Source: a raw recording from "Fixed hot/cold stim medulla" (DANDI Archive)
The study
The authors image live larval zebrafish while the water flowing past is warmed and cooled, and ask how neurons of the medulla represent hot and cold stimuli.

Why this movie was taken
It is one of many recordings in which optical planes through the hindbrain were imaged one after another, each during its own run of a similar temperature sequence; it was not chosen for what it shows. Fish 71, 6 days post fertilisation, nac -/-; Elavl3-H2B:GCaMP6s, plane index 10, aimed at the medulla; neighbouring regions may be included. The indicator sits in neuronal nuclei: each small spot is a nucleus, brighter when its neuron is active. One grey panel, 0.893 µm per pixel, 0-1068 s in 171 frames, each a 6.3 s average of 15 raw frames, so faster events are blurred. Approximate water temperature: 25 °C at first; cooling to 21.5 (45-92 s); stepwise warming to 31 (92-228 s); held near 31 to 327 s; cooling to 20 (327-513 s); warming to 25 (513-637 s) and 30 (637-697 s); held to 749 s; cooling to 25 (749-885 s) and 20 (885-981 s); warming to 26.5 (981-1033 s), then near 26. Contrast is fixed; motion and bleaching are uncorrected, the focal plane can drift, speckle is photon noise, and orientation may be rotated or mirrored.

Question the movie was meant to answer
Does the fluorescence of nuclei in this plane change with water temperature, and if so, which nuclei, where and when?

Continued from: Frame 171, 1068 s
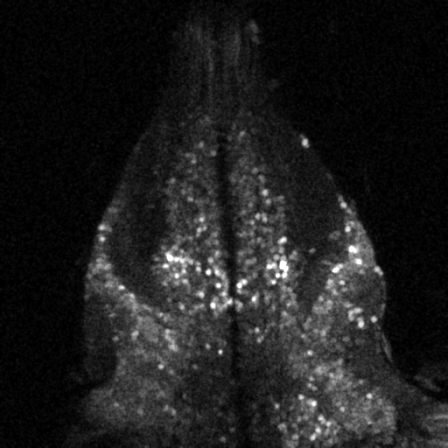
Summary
In larval zebrafish, skin thermosensory neurons send temperature signals to the medulla, where neurons can encode level, change or motor consequences. Here most medullary nuclei did not clearly follow temperature, but a few paramedian neurons flanking the midline did. They brightened in all three coolings (57-100 s; 383-433 s; 892-986 s). One followed in a similar plane stayed bright up to about 25 °C and faded above it in each warming (144-163 s; after 603 s, modest by 659-672 s; 1018-1055 s). Two other neurons beside the midline did the reverse, flaring at 27-31 °C in both major warmings (176-258 s; 659-729 s) and staying dim in comparable planes at 22-26 °C.

Superimposed were abrupt, widespread brightenings at 44, 503, 974 and 1062 s, at about 25, 20, 20.5 and 26 °C, lasting one to a few frames. The focal plane also changed repeatedly. One plane appeared at 113, 534, 647 and 999 s, each time during warming, and other recordings of this fish shift at similar points, so focus is partly locked to the stimulus.

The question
Yes, for a few nuclei. The paramedian pair and a nucleus across the midline were brighter in cold: where planes match, the pair was modest at 25 °C and strong below about 23 °C, and the opposite nucleus was strong at 22-25 °C and weak above 28 °C. The rise from a 25 °C baseline in the first cooling favours cold drive over release from heat suppression alone, although both sides were also bright at 6-13 s without cooling. Two neighbours beside the midline are the best heat candidates, but they flared partly with other cells. The transverse row and lateral-rim cell did not follow temperature consistently. Because plane changes coincided with temperature changes, apparent responses elsewhere are unreliable and the movie cannot give a map or proportion of responsive cells.

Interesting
1. The widespread brightenings look like population bursts. The one at 974 s happened mostly in place, and that at 1062 s repeated the pattern of 44 s, with nuclei smeared along the body axis as if the fish moved. Three other planes of this fish showed six comparable events, five late in cooling or in early rewarming (about 20-23 °C) and one just after cooling began, and none as large in heat. Cold may therefore make them likelier, perhaps by triggering struggles, but those near 25-26 °C show it is not required. Confidence is moderate that they are neural and low on the trigger; tail recording would test it.

2. Paired mid-hindbrain clusters brightened early in the last two coolings (339-377 s; 804-848 s), then faded as cooling continued. They could signal falling temperature transiently. Confidence is low: caudal-apex nuclei came and went alongside, suggesting temperature-linked tissue movement, and the clusters were also bright in the bursts at 44 and 1062 s. Depth-corrected imaging with repeated ramps of different speeds would test this.

3. Paramedian candidates on the two sides separated in early rewarming (113, 534 and 999 s), one fading as the other brightened. This looks like lateralised processing, but each split came with the same plane change, and the brighter side dimmed when the plane changed back at 609 s in steady 25 °C water. Confidence is fairly high that focus explains it. A calcium-insensitive nuclear marker would confirm this.

